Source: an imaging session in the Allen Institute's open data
# A film, flashed pictures and grey gaps recruit different somatostatin cells

For an hour, while one mouse watched flashed photographs, about half of the somatostatin neurons recorded in its visual cortex did very little. Then a film came on, and their rate of calcium events rose about elevenfold. The cells that had answered the photographs most strongly ignored the film. A third, small group had been busy in the grey gaps between photographs, and the film nearly shut it off.

All these cells carried the same genetic label and lay in the top quarter millimetre of cortex. This was the mouse's first day with six of the eight photographs. The cells that the film drove tended to favour the two it already knew, although that could reflect what those pictures showed rather than memory.

## The cells and the experiment

Somatostatin (Sst) neurons are inhibitory cells, many of which contact the dendrites of pyramidal neurons. They collect excitation from the surrounding network, so they are well placed to return inhibition in proportion to its activity. They and another inhibitory class, the VIP cells, suppress each other (Millman and colleagues, eLife, 2020). In layer 4 of primary visual cortex, Sst cells become more active as a grating grows familiar over days (Hayden and colleagues, Journal of Neuroscience, 2021). Such accounts often treat Sst cells as one population.

This Allen Institute session followed them in an adult female mouse, using the calcium indicator GCaMP6f at about 11 frames per second. Four areas were imaged together, each at two depths between 103 and 219 micrometres. Six of the 68 outlined cells looked like dendrites or echoes of a cell at the other depth. The remaining 62 comprised 23 in primary visual cortex (V1), 9 in the lateral area (LM), 22 in the anterolateral area (AL) and 8 in the anteromedial area (AM). Cells that stayed silent throughout would mostly have been missed.

A picture appeared for a quarter of a second every three quarters of a second, with grey in between. It repeated, typically about twelve times, and then changed. Licking after a change earned water. About 4% of flashes were left out. Five minutes of grey screen came before and after the task, and the session ended with ten showings of a 30-second film, of which nine were usable.

The mouse was mostly a spectator. It caught 20 of 63 changes in the first 13 minutes and only 6 of 275 afterwards. It also sat still: the wheel exceeded 2 centimetres per second for less than 1% of the task. The session therefore says little about decisions, but running cannot explain what the cells did.

Response sizes below are rises in fluorescence relative to a cell's resting brightness, with the surrounding glow subtracted. All measurements come from this one session.

## The strongest picture responders ignore the film

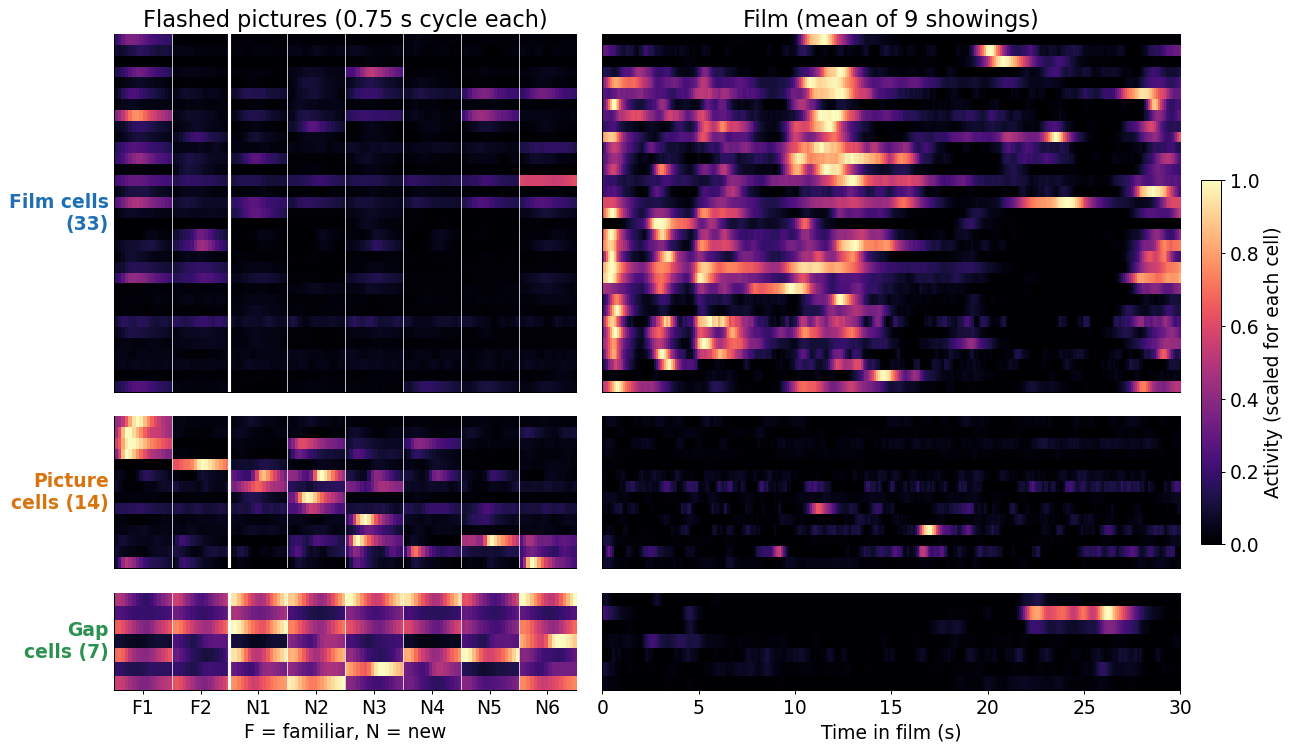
Each row in the figure is one cell, on the same scale for pictures and film. Three patterns account for 54 of the 62 cells. The other eight responded weakly or unreliably. The names used here describe activity and are not established cell types.

The 33 "film cells" repeated their response from one showing to the next, with a median correlation of 0.61, far above that of time-shifted traces. Their median peak was 102% for the film and 14% for their best picture. Eleven had no clear response to any flash. Their median rate of calcium events, which probably mark bursts of spikes, was 1.6 per minute over the whole task, about 7 during their best picture and 18 during the film.

The 14 "picture cells" responded to flashes but had no reliable film response. Their median peak was 81% for the best picture and 9% for the film, close to the noise. The remaining seven, the "gap cells", were least active just after each flash began.

Sorting cells by their responses guarantees some contrast between groups, and weakly responding cells bridged the film and picture groups without a clean break. The extremes were nevertheless far apart. Ten picture cells peaked at least five times higher for a picture than for the film, and the eight strongest picture responders in the whole sample were all picture cells. They had not simply faded before the film began: in the last ten minutes of the task they still reached 57% to 253%, whereas none exceeded 23% in the film. Among the other cells there was no steady trade-off, and across all flash-responsive cells the inverse relation was weak (rank correlation −0.25, not significant).

A plausible explanation is that the two groups sample excitation differently. Excitatory synapses onto Sst cells are known to strengthen during a train of spikes, which would favour a continuous film over a brief flash. Picture cells may depend on a few strong, narrowly tuned inputs. They might well answer a different film that contained their preferred feature.

## Film cells rise and fall together across areas

Film cells occurred in all four areas, though only one lay in AM, and they did not divide the film evenly among themselves. Most were active in its first half and again in its last seconds. Between seconds 17 and 27 their mean activity fell to about a quarter of its level elsewhere, and 29 of the 33 shared this lull. One common time course accounted for 43% of the variation in their average responses, against 20% when the responses were shifted in time relative to each other.

The first showing was the strongest in 31 of the 33 cells, at a median of 2.6 times the later ones. It drew 42 events per minute, against 17 afterwards. The pupil was also widest then, so either adaptation or fading arousal could explain the drop.

The average responses of pairs in the same area had a median correlation of 0.48, and those of pairs in different areas 0.33. Their departures from the average on individual showings were shared as well, at 0.36 within an area and 0.30 between areas, or 0.24 and 0.19 without the first showing. Stray light or background glow is an unlikely source, because picture cells in the same fields stayed flat. There were also soloists, including a few V1 cells that each marked a single moment of the film.

Much of this group therefore behaves like a common inhibitory signal spread over several visual areas. It may follow some broad property of the scene, such as motion or contrast, through the pooled activity of nearby pyramidal cells. The film's frames were not available to test that guess.

## Film cells favour the two familiar pictures

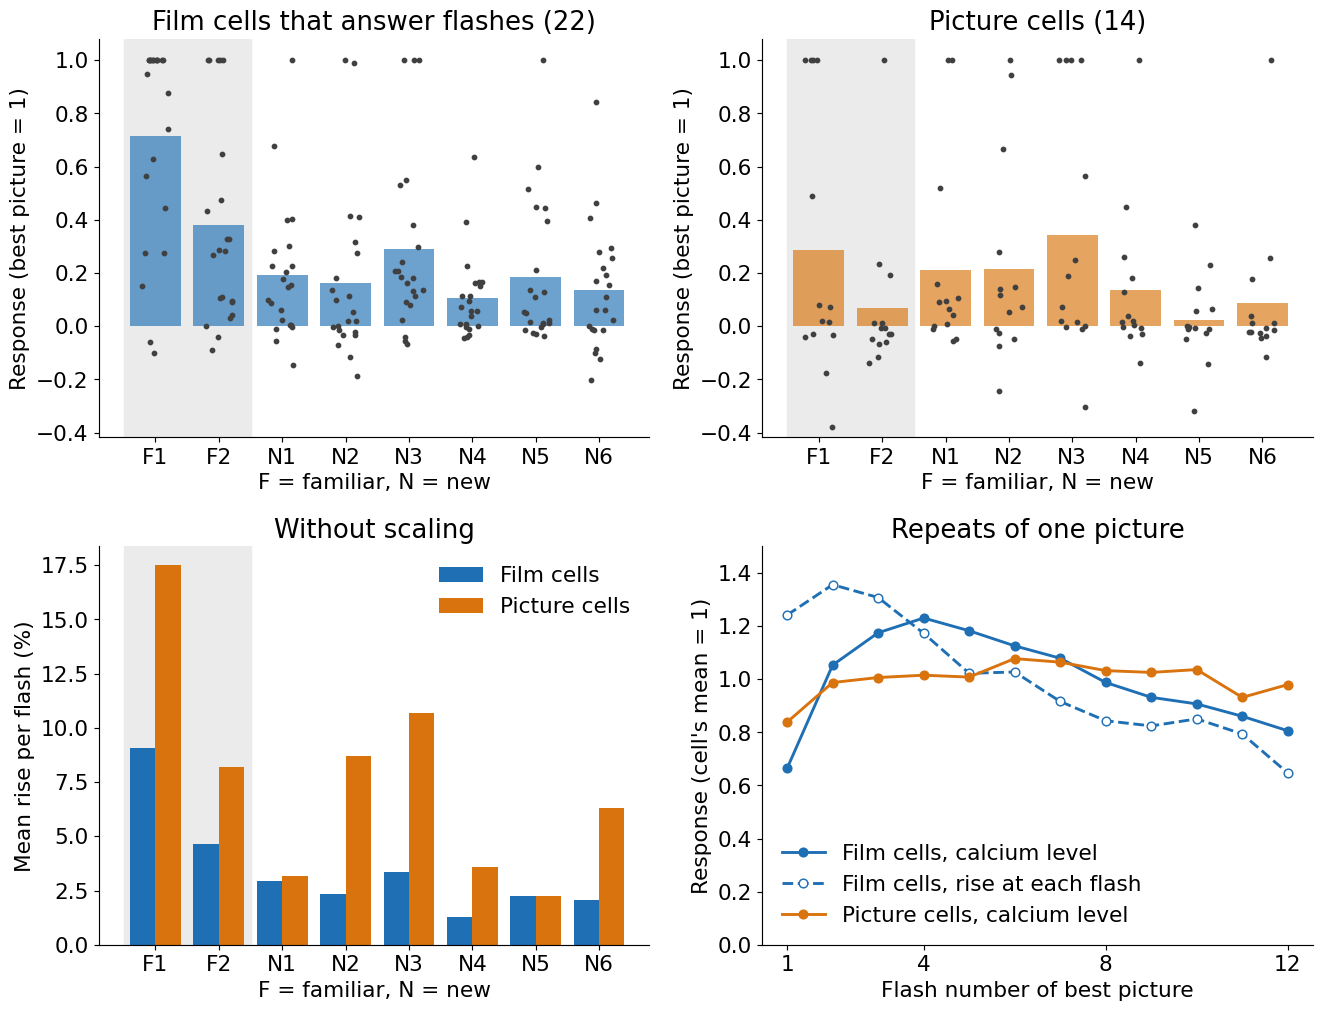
Of the 22 film cells that also answered flashes, 16 responded best to one of the two familiar pictures. An even spread would give five or six. With each cell scaled to its best response, familiar pictures drove the group 3.1 times as strongly as new ones, and the two familiar pictures ranked first and second of the eight.

Picture cells were more divided. Five of 14 preferred a familiar picture, and six responded more to familiar than to new pictures on average, compared with 19 of the 22 film cells. Those five, however, were all among the eight strongest responders. Without scaling, familiar pictures therefore led in both groups, by a factor of 2.2 in picture cells and 2.9 in film cells. What set the film cells apart was how widely they shared the preference. Gap cells leaned the other way, with a median of 1.6 times as many events among new pictures as among familiar ones.

The film cells' bias survived changes of state. The ratio was 3.0 away from licking, 2.5 when the pupil was small and 3.7 when it was large. It also survived practice. Each new picture was flashed more than 560 times, yet the ratio in successive quarters of the hour was 3.2, 2.8, 3.8 and 2.6, with no steady approach to equality.

This fits the published growth of Sst activity with familiarity. If memory is the cause, the change needs longer than an hour. However, one familiar picture supplied most of the effect, being the favourite of 11 of the 22 cells. The second was only slightly ahead of the best new picture. Any given pair of pictures has a 1 in 28 chance of taking the top two places, and these two may simply contain features that suit Sst cells. A single session cannot separate memory from picture content.

## Film cells weaken as a picture repeats

The lower right panel above follows the cells through repeats of their best picture. Calcium in film cells stood about twice as high on the third to fifth flashes as on the first. In picture cells the factor was 1.3.

Much of this is calcium left over from the previous flash. The fresh rise at each flash grew only by a factor of 1.1 in film cells, or about 1.5 allowing for the decay beneath it, and events became more frequent in only 13 of the 22. An early build-up of firing is therefore uncertain. The later decline was clear. By the tenth to twelfth flashes, the film cells' response had fallen to 68% of its size on the third to fifth, with 20 of 22 declining. Picture cells kept about 90% and showed no consistent decline.

Film cells are thus most active in the first few seconds after their preferred picture arrives. Adaptation in the cells or their inputs could produce the decline. A brief wave of arousal may contribute, since the pupil widened by about 4% over the first flashes and then narrowed, but the response still fell to 79% after allowing for pupil size.

## Seven shallow cells are active between pictures

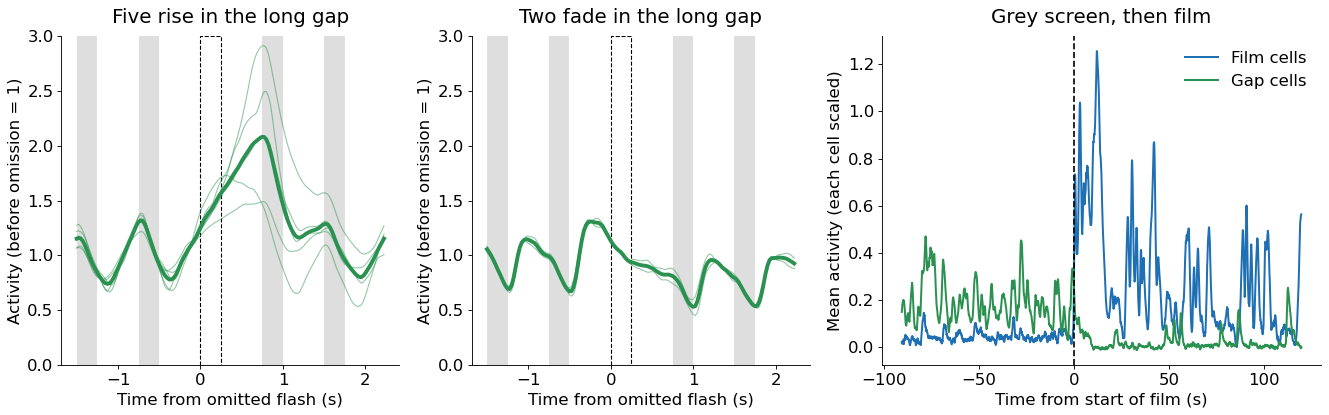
The gap cells ran opposite to the flashes, which are the grey bars in the figure. Their signal fell by 31% to 50% in each cycle, reached its trough 0.25 to 0.43 seconds after the picture appeared, and recovered during the grey. Four were in AM, two in V1 and one in LM. All lay at 103 to 135 micrometres, making up 7 of the 36 cells in the shallower fields and none of the 26 in the deeper ones.

Although they were only 11% of the sample, they produced 45% of all calcium events during the task, at a median of 38 per minute. They did not need the rhythm of the flashes to be active. On the long grey screen after the task they still had a median of 27 events per minute, against 0.4 for film cells.

Omitted flashes separated them into two kinds. Five continued upwards, reaching 1.4 to 2.5 times the level they usually had just before a flash, and four of these climbed until the next picture cut them off. The other two, both in AM, fell to about two thirds of that level. These two apparently respond to a picture's disappearance, and each had its own favourite picture.

The climb during an omission looks like a signal of surprise, but it began before the flash was due and passed smoothly through that moment. Release from suppression would be enough to explain it. Electrical recordings in the same task also found uninterrupted ramps in visual cortex (Nitzan and Buzsáki, Science Advances, 2025).

The film fits this reading. It cut the calcium signal of all seven cells, to a median of 10% of their level on the preceding grey screen. The drop came during the first showing, when the pupil was as wide as before. Four of the seven clearly regained some activity in seconds 17 to 27, just when the film cells fell quiet. Gap cells may be inhibited by film cells, or both may follow the same input with opposite signs.

This behaviour is better known from VIP cells, which are suppressed by familiar pictures and ramp during omissions (Garrett and colleagues, eLife, 2020). The match is incomplete, because VIP cells in that study were excited by new pictures, whereas these cells dipped after flashes in a mostly new set. They could be a shallow Sst subtype or another class caught by the label. This mouse line is known to mark some fast-spiking interneurons (Hu and colleagues, Frontiers in Neural Circuits, 2013).

## Activity grows with arousal, more for some pictures than others

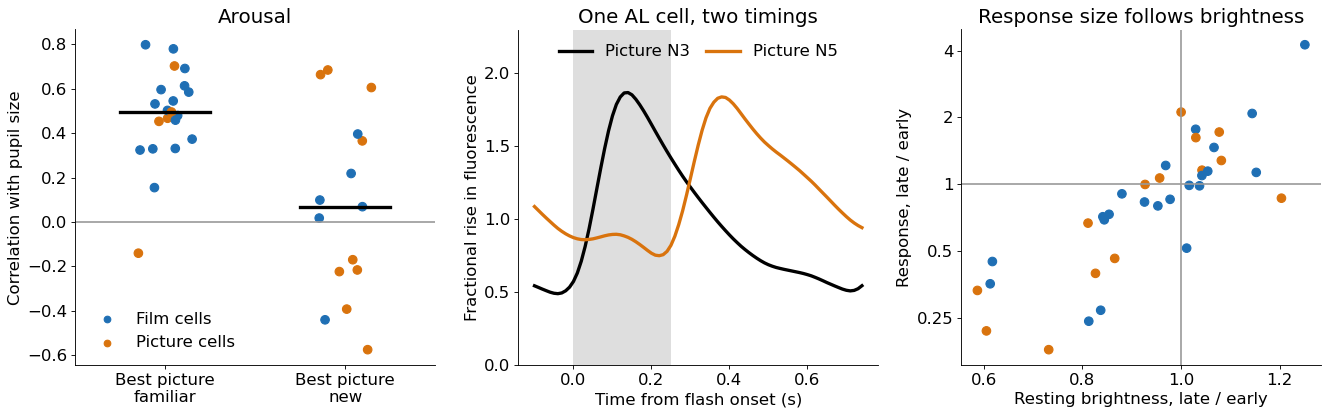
Even in a still mouse, pupil diameter varied nearly twofold, and the cells followed it. In 21 of the 22 flash-responsive film cells, activity during the best picture grew with pupil size. From one run of repeats to the next, the median correlation was 0.43, whereas time-shifted pupil records mostly gave values between −0.18 and 0.15. It remained 0.39 after allowing for licking, wheel movement and brain motion as well as elapsed time. Activity was 1.5 times higher with the pupil in its widest third than in its narrowest. For gap cells the factor was 2.5, so the two groups that the screen drives in opposite directions move the same way with arousal.

Unexpectedly, the link depended on what a cell preferred, as the left panel shows. The median correlation was 0.50 in the 21 cells whose best picture was familiar, and 0.07 in the 15 whose best picture was new. Allowing for eye position, which shifted with pupil size, gave 0.57 and 0.21. The difference also appeared within cells: of 21 that answered both kinds of picture, 18 followed the pupil more closely during the familiar one. One guess is that arousal-related transmitters amplify the same inputs that training has strengthened. Picture content could equally matter, because the weak links came mainly from cells that preferred three of the six new pictures.

## Cells are selective and keep their preferences

These cells carried precise information about the scene. On a sparseness scale from 0, for equal responses to all pictures, to 1, for a response to only one, picture cells scored a median of 0.89 and flash-responsive film cells 0.72. The best picture triggered a detectable event on 44% of flashes in picture cells and 12% in film cells. Across the population, about 5% of cells had an event on any one flash. Rare giant events did not dominate: in the more active cells, the largest tenth of events supplied about a quarter of the summed event size.

Two picture cells in AL stood out. One responded almost exclusively to the second familiar picture, with activity nine times that for its next best and a peak near 500%. Most of its rise came as the picture vanished. The other, in the middle panel above, reached nearly equal peaks for two new pictures, but at 0.14 seconds for one and 0.38 seconds for the other. The difference matches the length of the flash and held in both halves of the hour. It seems to answer the arrival of one picture and the departure of the other, as would a cell whose inputs detect a local change of brightness in one direction.

Of the 36 cells excited by flashes, 31 had the same favourite in both halves of the task, and their response profiles had a median correlation of 0.96. Population patterns from the first half hour identified the picture on 90% of single flashes in the second, where chance is 12.5%.

Response size was much less constant. In 19 of the 36 cells it depended on the horizontal position of the eye, where chance would give about two. A few responded six or seven times more strongly with the eye towards one side than the other, as expected of cells tuned to a small part of the picture.

Size also changed slowly over the hour. For the same new picture, one V1 cell's response grew fourfold while another's in the same field shrank to a fifth. This resembles learning, but such changes closely followed each cell's resting brightness (rank correlation 0.84, right panel). The likely cause is cells drifting into and out of focus.

## What this suggests about the circuit

In this mouse, what was on the screen largely determined which labelled cells were active. A continuous film engaged a large, correlated group that also favoured the two familiar pictures, one in particular. Particular still pictures engaged a few sharply tuned cells, and a blank screen left a shallow minority active. If the pattern holds in other animals, an average Sst response to flashed pictures gives most weight to a few picture and gap cells, and largely misses the group that responds during continuous vision. Whether these groups are distinct molecular types, and whether they inhibit different targets, remains open.

